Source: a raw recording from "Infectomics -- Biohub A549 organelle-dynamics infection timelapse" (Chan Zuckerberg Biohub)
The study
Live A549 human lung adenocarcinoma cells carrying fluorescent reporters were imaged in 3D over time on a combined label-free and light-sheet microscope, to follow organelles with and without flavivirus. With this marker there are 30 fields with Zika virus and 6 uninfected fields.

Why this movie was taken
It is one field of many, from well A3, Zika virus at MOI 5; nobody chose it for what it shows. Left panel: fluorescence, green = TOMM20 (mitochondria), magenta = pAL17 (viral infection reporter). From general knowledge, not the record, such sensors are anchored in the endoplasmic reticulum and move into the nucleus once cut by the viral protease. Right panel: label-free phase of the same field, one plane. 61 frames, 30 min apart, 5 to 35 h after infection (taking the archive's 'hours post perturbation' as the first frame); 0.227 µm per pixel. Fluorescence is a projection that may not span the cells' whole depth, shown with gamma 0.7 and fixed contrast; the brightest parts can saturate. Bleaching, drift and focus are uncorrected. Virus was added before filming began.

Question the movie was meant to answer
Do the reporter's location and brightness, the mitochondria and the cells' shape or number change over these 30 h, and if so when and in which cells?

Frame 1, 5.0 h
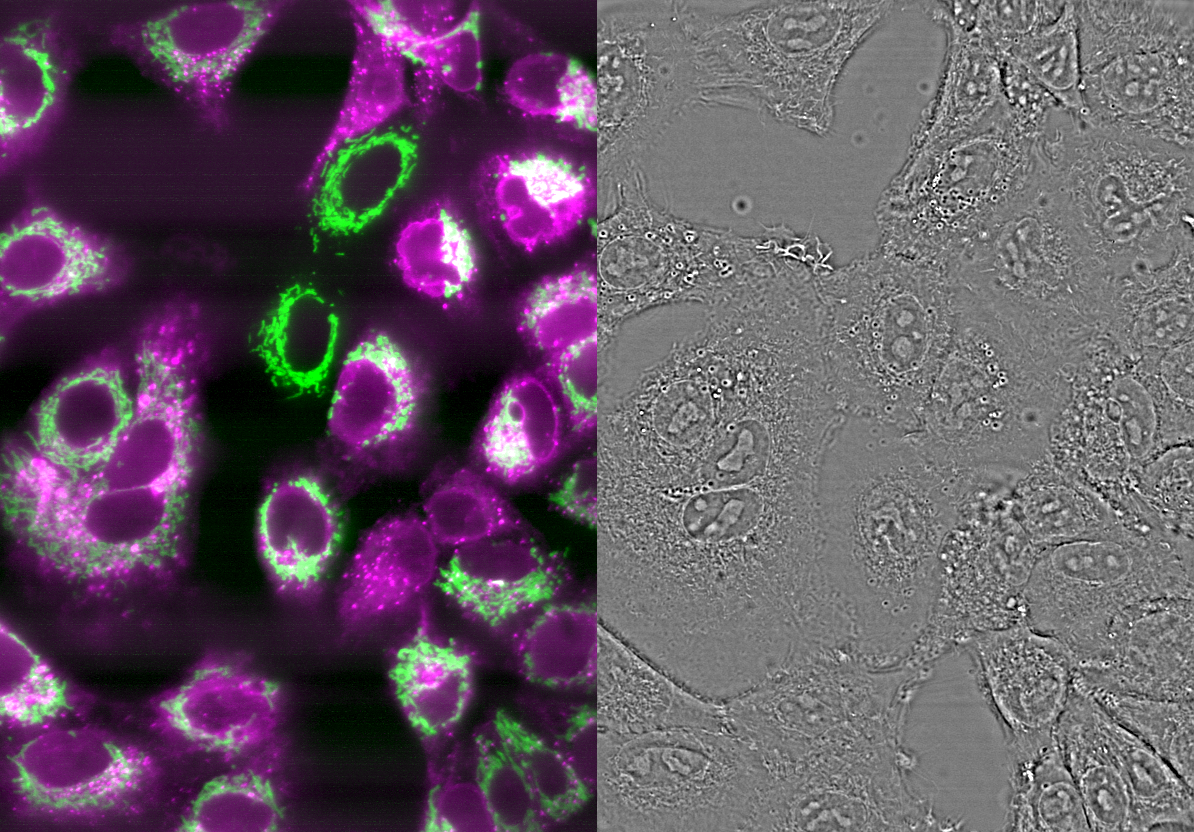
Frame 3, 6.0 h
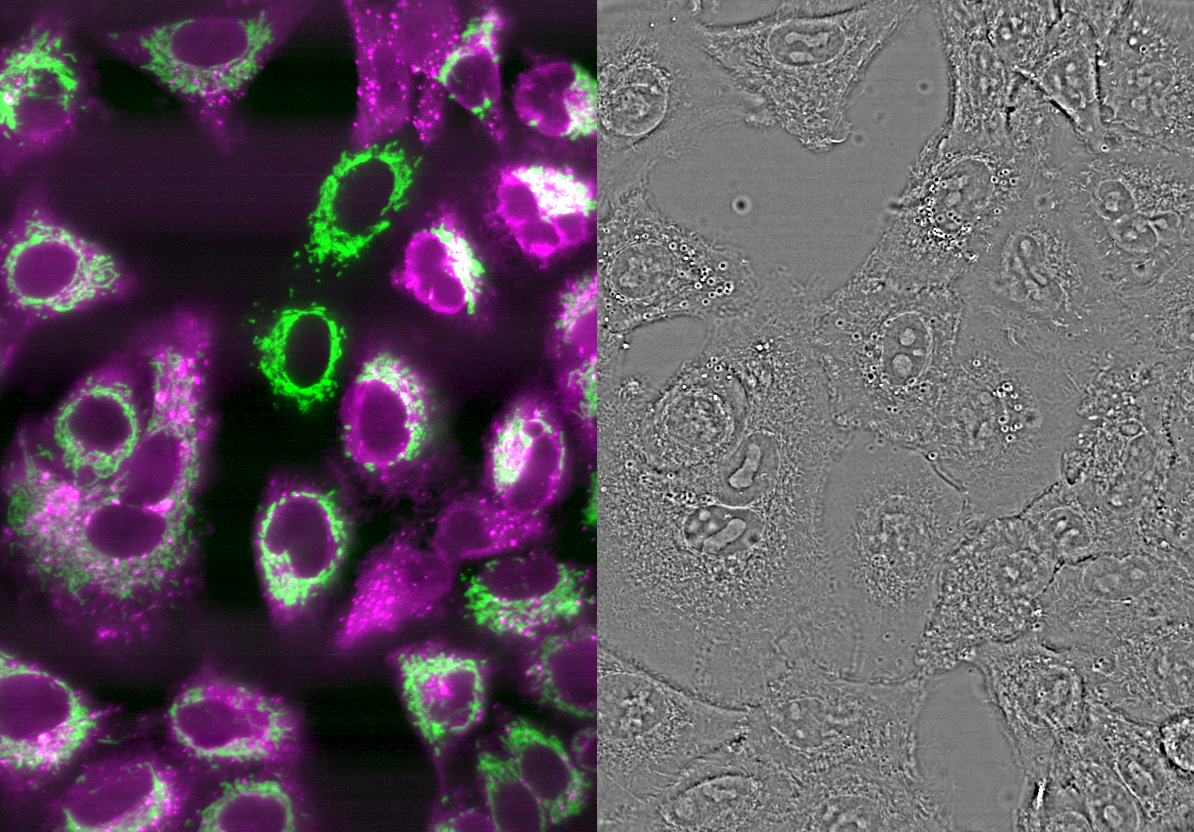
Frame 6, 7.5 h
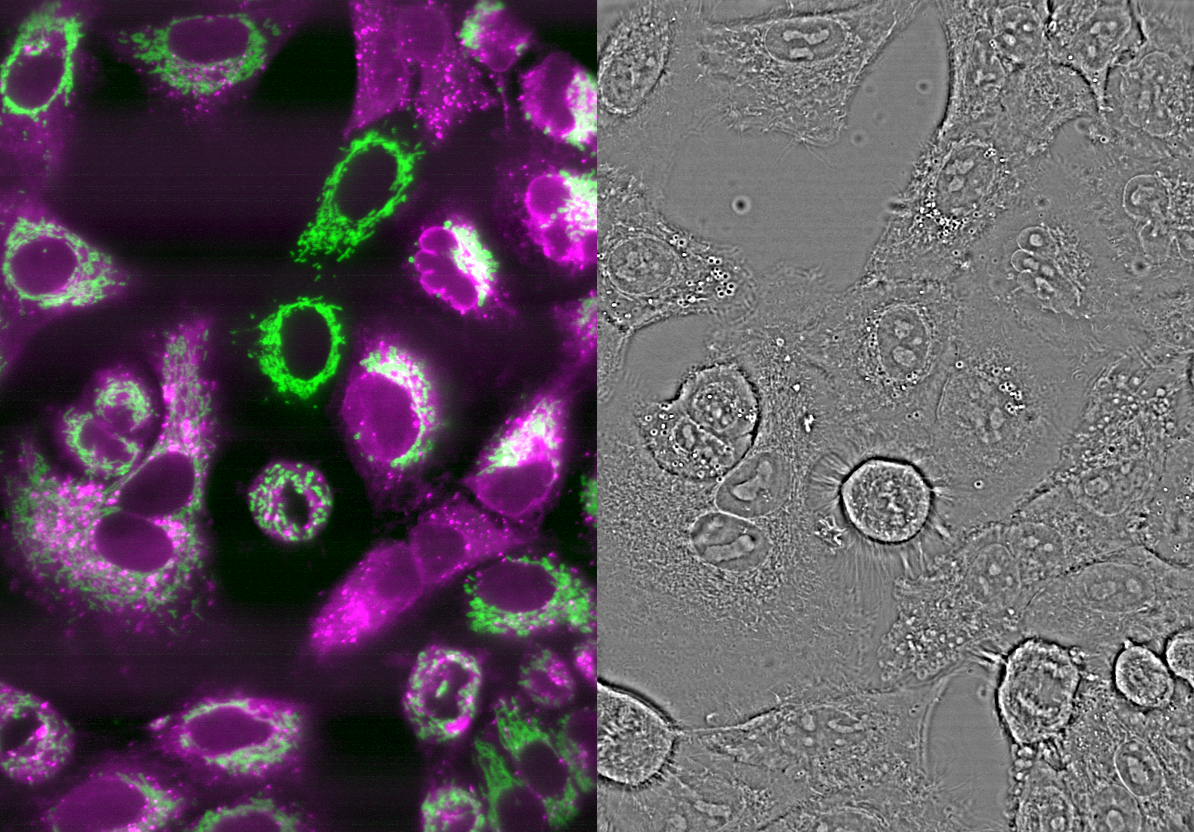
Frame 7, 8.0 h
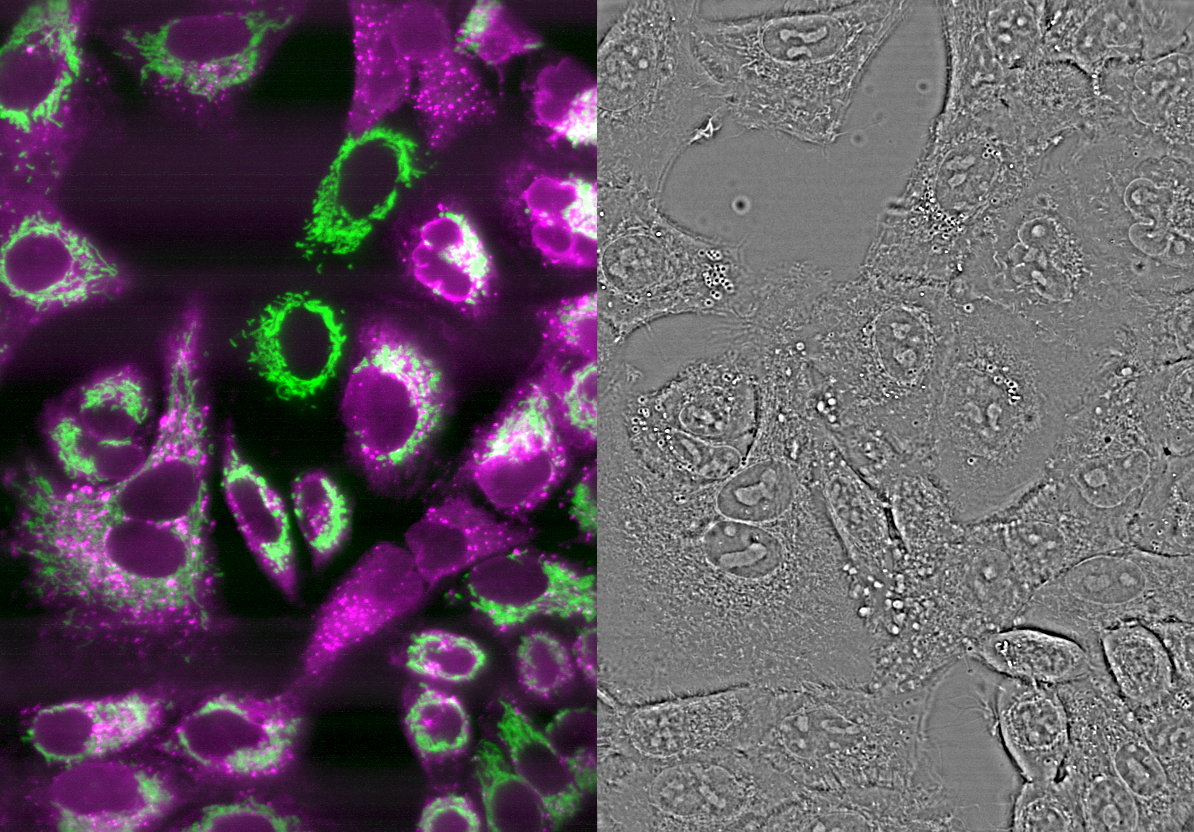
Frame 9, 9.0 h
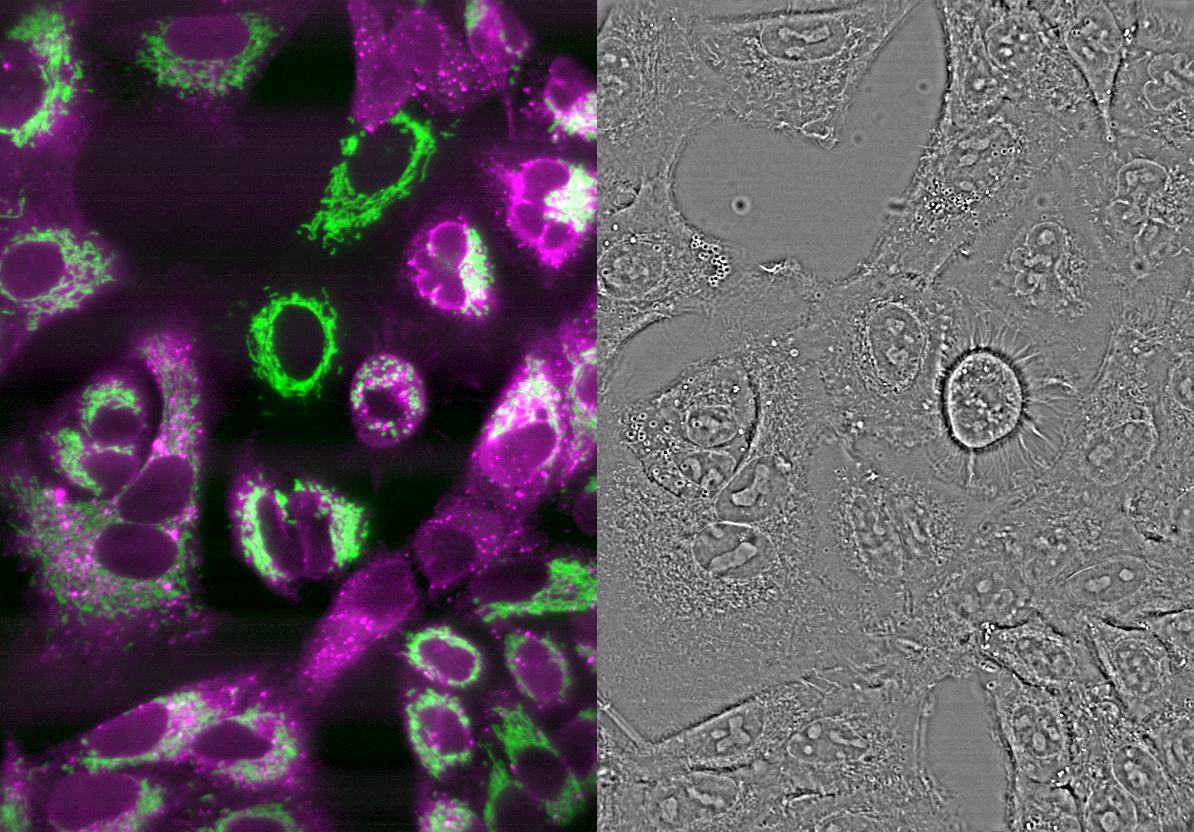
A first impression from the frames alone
Whole lineages keep uncleaved, rim-like reporter to the end despite MOI 5, and sisters agree. Seen: both central sisters keep pAL17 on the nuclear rim with dim interiors to 35 h. The left pair also stays dim until one of them divides at about 34 h, and the triangular cell stays dim until it contracts. Neighbours in contact with switched or dying cells stay unswitched for many hours. Established: if MOI 5 meant five infectious hits per cell, randomly distributed, under 1% of cells should escape. Inference: the effective dose was lower, or some lineages resist entry or replication, perhaps through interferon or cell state, and daughters inherit this. Agreement within pairs, together with the near-simultaneous switching of the 9.5 h pair, suggests fate was partly set before division.

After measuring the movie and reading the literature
Many cells never switch on Zika infection reporter
In one field given Zika virus, 8 of 12 nuclei in six followed sister pairs never filled with the infection reporter over 30 hours and several of those cells divided again; sisters agreed in 11 of 12 pairs over three fields, but once each field is considered separately this is only weakly beyond chance.

First, what could not be tested: there is no virus stain, so unfilled does not prove uninfected, and unrelated neighbours at matched distance were not compared.

Seen: in this Zika field 8 of 12 nuclei in six followed sister pairs never filled with the reporter. The central pair is the clearest (nucleus/cytoplasm 0.13-0.37, against 2.7-3.8 for strongly filled nuclei). The left pair and two more pairs also stay unfilled by eye. A cell of the left pair, a cell of the lower-right pair, and the triangular cell, which the first reader thought contracted, all divide near 34 h. Rim-only cells remain at 35 h in 3 of 3 other Zika movies, and strongly filled nuclei are absent in 2 of 2 uninfected ones.

Sisters agreed in 11 of 12 pairs over three fields: seven filled, four unfilled, one split. The split pair, in well B4, was seen at mitosis; the right nucleus rises from 0.34 to 2.13 between 19.5 and 30.5 h while the left stays at 0.37-0.52 and enters mitosis at about 34.5 h. Both read 0.8-1.0 at 13.5 h, when cytoplasm was dim, so that early value is uninformative or against.

The agreement is weaker than it looks. In B3 and B4 nearly every followed sister fills, so agreement there says nothing. In the main field chance gives whole-pair agreement with p 0.03, or 0.14 without two pairs whose ratios overlap (P3, scored filled, 0.74-0.83; P4, scored unfilled, 0.83-0.91 at 35 h). Scoring was by eye and unblinded. Close timing within pairs is suggestive, but unrelated B4 cells fill in the same hours, and P6's mother divides beside dying cells.

Image handling: a projection that misses part of a cell could blur rim and nucleus and change borderline calls such as P3 and P4; it cannot easily make central-pair and filled nuclei differ tenfold in one film. Bleaching affects every movie, so only within-cell ratios were used.

Inferred, untested: mothers already infected pass virus to both daughters, uninfected mothers to neither, and later spread gives late filling and the split. Fewer followed cells filled than five random infectious hits per cell would predict, so the effective dose was probably lower, though interferon, shown for Zika in A549, could contribute. Inherited resistance is not needed.

The record has no paper. The nearest work opened shows sister-fate agreement under cisplatin with a proximity control; a dengue sensor shows similar kinetics. What is left as new is a small description, of modest interest.

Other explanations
(1) Shared neighbourhood (local virus, interferon, spread) rather than kinship. FOR: sisters stay adjacent; filled cells cluster in A4 and B4; matched-distance test not run. AGAINST: P4 touches filled cells and P1 lies next to the dying P3 pair without filling; the B4 split sisters are side by side. About 0.2 as main cause.
(2) Heritable resistance or interferon state. FOR: A549 makes interferon through RIG-I when Zika-infected (PMC7349056), and interferon cuts Zika over 100-fold there (PMC7290589 abstract). AGAINST: late filling of long-dim cells, one split pair; no marker here. About 0.1.
(3) Reporter failure in infected cells. FOR: no NS3 stain. AGAINST: reporter present, cells dividing, some dim cells later fill. About 0.08.
(4) Chance agreement within fields: explains the sister part if P3 and P4 are dropped (p 0.14); it does not explain why cells stay unfilled.
(5) Focus, bleaching or projection as cause of the rim/filled contrast: about 0.02; for borderline cells such as P3 and P4 it could shift the score.

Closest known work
Nearest opened: PMC6299096 (passages read): colon cancer cells under cisplatin; sisters share fate about 80% against about 53% expected, and not by proximity. Same logic, with the distance control missing here; drug, not virus.
PMC9640912 (passages read): ER-anchored protease-released nuclear reporter with dengue in U2OS; translocation from about 8 h, half-maximum about 14 h, none in mock. Same kind of readout; passages read do not treat sisters.
PMC7349056 (passages read): Zika in A549, RIG-I dependent interferon; bulk.
Abstract or opening only: PMC7290589 and PMC7592918, PMC13307960, PMC4697819; none shows Zika lineages.
Left as new: a small descriptive count of sister fates under Zika in A549, with one clear split pair; not an established effect.

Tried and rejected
TOMM20-poor identity as protection: similar cells fill. Triangular cell's contraction as death or switching: it divides. A side-by-side split pair in A4 as sisters: both present at frame 1, no division seen. P5: mother already filled. Pooled p about 0.006 as proof of sister agreement: rejected, driven by differences between fields. B4 synchrony as proof: weak, unrelated cells nearby fill in the same hours. Not counted: late divisions (short follow-up), a weakly filling B4 pair born 12-13.5 h, and bottom- and right-edge pairs in the main movie not traced surely; leaving these out may bias the count. No final infected fraction or effective dose was computed, since filled cells die and unfilled ones multiply.

